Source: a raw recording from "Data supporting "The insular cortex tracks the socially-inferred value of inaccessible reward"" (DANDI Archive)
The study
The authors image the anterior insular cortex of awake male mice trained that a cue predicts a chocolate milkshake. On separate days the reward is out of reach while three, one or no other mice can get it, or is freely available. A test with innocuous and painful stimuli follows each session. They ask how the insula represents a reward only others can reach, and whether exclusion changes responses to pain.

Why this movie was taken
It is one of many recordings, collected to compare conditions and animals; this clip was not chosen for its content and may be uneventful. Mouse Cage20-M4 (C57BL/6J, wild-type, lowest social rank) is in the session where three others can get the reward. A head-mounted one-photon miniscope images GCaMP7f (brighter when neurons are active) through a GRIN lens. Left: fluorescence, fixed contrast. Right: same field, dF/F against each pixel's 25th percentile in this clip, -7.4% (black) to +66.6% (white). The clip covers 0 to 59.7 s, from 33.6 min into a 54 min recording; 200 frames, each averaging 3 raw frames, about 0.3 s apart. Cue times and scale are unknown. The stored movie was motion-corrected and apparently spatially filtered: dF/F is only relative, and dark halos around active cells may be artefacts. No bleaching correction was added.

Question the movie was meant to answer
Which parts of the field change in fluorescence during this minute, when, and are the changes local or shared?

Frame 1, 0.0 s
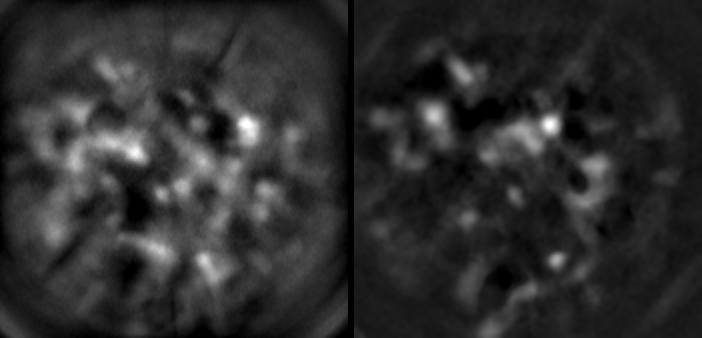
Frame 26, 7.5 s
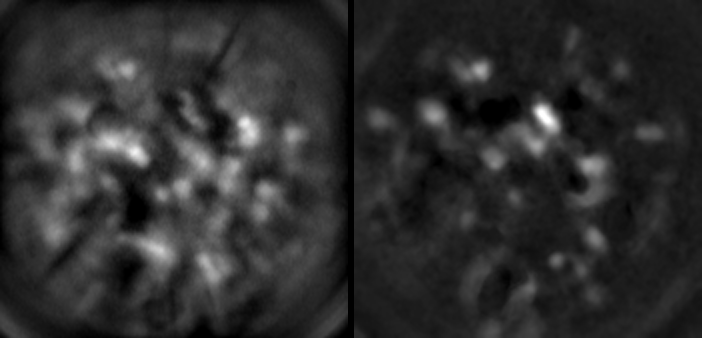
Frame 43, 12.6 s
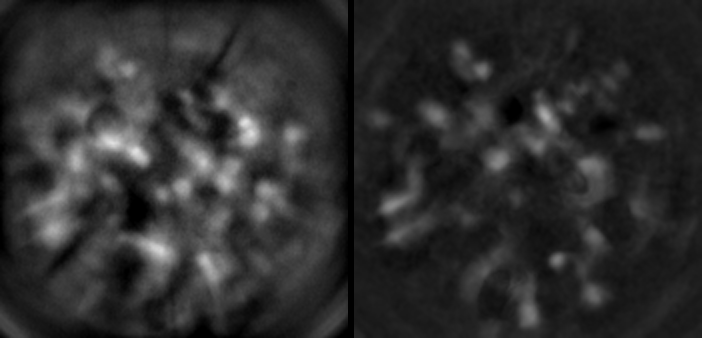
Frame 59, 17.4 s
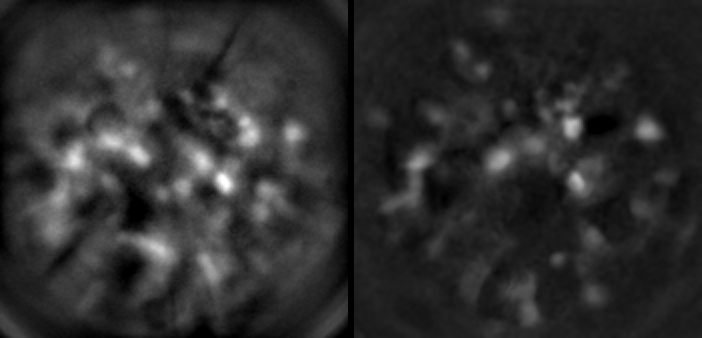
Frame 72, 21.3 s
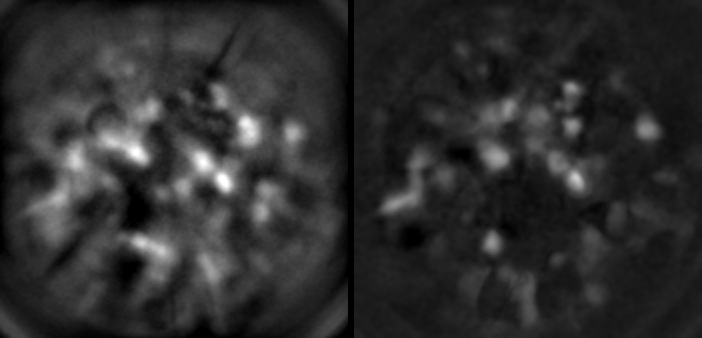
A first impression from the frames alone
Several dark patches sit on sites that are active at other times, so some may be quiet cells rather than halos. Seen by eye: the large dark patch of about 0-10 s lies where the upper-left-of-centre cell is strong at 22-31 s. The dark core inside the crescent (0-12 s) becomes the compact right-of-centre neuron (16-33 s). The dark spot near 15-18 s is at the brightest raw site, which rises later. The lower cell of the upper-left-of-centre pair is active to about 31 s and its site is dark from about 49 s. The late dark spot under the compact top cell lies close to the early elongated leader. The notes mostly treat darkness as filter halo. Inference: some patches could be cells moving between high, resting and low states, including a real pause in tonic firing. Negative filter lobes from active neighbours remain a strong alternative, because a dF/F value below the 25th percentile is only relative.

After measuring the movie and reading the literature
Dark patches are mostly active cells at low
In this one-minute recording from a mouse's insular cortex, at four of five noted dark patches the signal itself falls far more than the shadow of bright neighbours can explain, and the sites also brighten in the same minute, so they look dark mainly because 'zero' was set above their low level; a true pause in firing is not shown.

The tests that would settle this, unfiltered data and a window long enough to see each cell's rest, were not available. Within this clip, four of five named dark patches (A-D) are too deep to be mainly shadows of bright neighbours, and the sites brighten in the same minute. A true pause in firing is not shown at any.

What is seen: A sits near 75 units for 9 s, climbs to 127 and decays to 85. The crescent core, B, is flat near 105 until a step at about 12 s, reaches 154 and returns to 105. C starts high, declines for 19 s, then steps up three times. D peaks at 26 s and decays to about 103. A, B and D rank in the top 2% of 488 random sites for brightening; C (clipped by the display) and E do not. E declines late and has no matching active outline.

Shadows do exist: the field mean is constant, and fast rises in four of four movies share a dark surround. Sources outside each site reproduce most of the ring at three of three hand-picked halo points, but under a quarter of the dark-active differences at A-D. An injected neighbour is 90-100% recovered with the fitted kernel, and the halo share stays at or below 21% across three kernels, about 29% after correcting for the worst recovery. Against this, about 45% of A's deficit relative to its own end level is predicted from neighbours, the model misfits B by 6 units there, and automatic halo controls were only 52% recovered. Dark and bright shapes are inversely correlated, but so are those of random sites, so I withdraw that argument.

The display itself produces the darkness. Zero is each pixel's 25th percentile in a one-minute excerpt, so slowly decaying cells must spend time below it. Half-fall time is about 11 s at 22 of 37 strong sites; 10 had not halved by the end. Simulated cells with such decays and no pauses give dark sites on cells. Averaging three frames cannot do this; band-pass filtering adds a share.

Cause is inferred. One of five sites, C, falls and recovers, but gradually, within decay rates elsewhere.

Dark sites occur in five of five other movies, including tone-only, but in the main clip only 8 of 17 lie on highly active pixels, and I could not separate cell from halo in the others.

The source paper already allows real negative transients; PMC7815594 argues they should be kept. What is left is a quality check on one clip, not new biology.

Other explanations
1. Negative filter lobes as the main cause (about 10-15% at A-D). For: the movies behave as band-passed (constant field mean; median surround trough of about -3.6 to -6% with near-zero net volume over fast rises in 4 of 4 movies). The ring round the bottom cell is about -10% deep and is halo. Up to 45% of A's dark-versus-end deficit may be halo. Against: halo share at most 21% (about 29% corrected) of the dark-active differences.

2. A real pause in tonic firing (about 8% at C, less elsewhere). For: 1 of 5 sites (C) falls and recovers; D ends below its early level. Against: C falls 1.4-2.7 units/s, within decays at A, B and D (up to 2.4-2.9); its steepest 1.5 s fall is 5.6 against a rise of 21.4. A and B begin dark, so no prior firing is seen. No spikes or cue times.

3. Motion or focus (<5%): shift SD <0.07 px, sites darken at different times. Local defocus not excluded.

4. Bleaching (<5%): A and B are dark first and rise later.

5. E: slow local decline, 0-11% halo, no matching active outline. Unresolved.

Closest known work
Nearest: PMC7815594 (opened, passages; 'Calcium Imaging and the Curse of Negativity'). Same: negative deviations from baseline can be real inhibition of tonically active neurons and should be kept. Differs: zebrafish and simulation, no spatial-filter halo. Left as new here: only a per-site estimate of how much of the darkness in this clip is halo; no new biology.
PMC12132339 (opened, passages): source; allows negative transients, no halo analysis seen.
PMC8032960 (opened, passages): F0 choice changes interpretation and can yield negative amplitudes; rats, other baselines.
PMC5871355 (opened, passages; CNMF-E): spatial filtering distorts initial footprints; traces constrained non-negative.
PMC7529241 (opened, passages): agranular insula has a few Social-OFF cells (10 of 737) whose event rate falls in social contact; our clip has no behaviour to align.

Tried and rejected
- Inverse footprint match, used in my first draft: withdrawn, because random sites show it too (median -0.38; halo point h2 reaches -0.67).
- Halo-fraction census: dark sites 0.06-0.30 by movie (main 0.21), automatic halo controls 0.25-0.52 (main 0.52). It fails to separate them in at least two movies (0.30 against 0.25, 0.29 against 0.26), so it is not used.
- Filter reversal with the stronger setting removes the dip shape of halo controls only partly (r about 0.81); the weaker setting leaves them as they were (r 0.99), so it is weak evidence alone.
- Narrow kernel over-recovers the injected halo (about 1.6 times); wide kernel with r>10 recovers only 8-22%, so that setting is uninformative.
- Anticorrelated partners: 14-33 px away, shared slow trends, uninformative.
- Abrupt pauses (falls faster than rises): 0 of 17 main-clip sites; 10 of 78 in other movies, mostly shallow, some partly halo-explained, two at clip start. Not established or individually excluded as pauses.
- CNMF-E on unfiltered data: not possible with the files supplied.

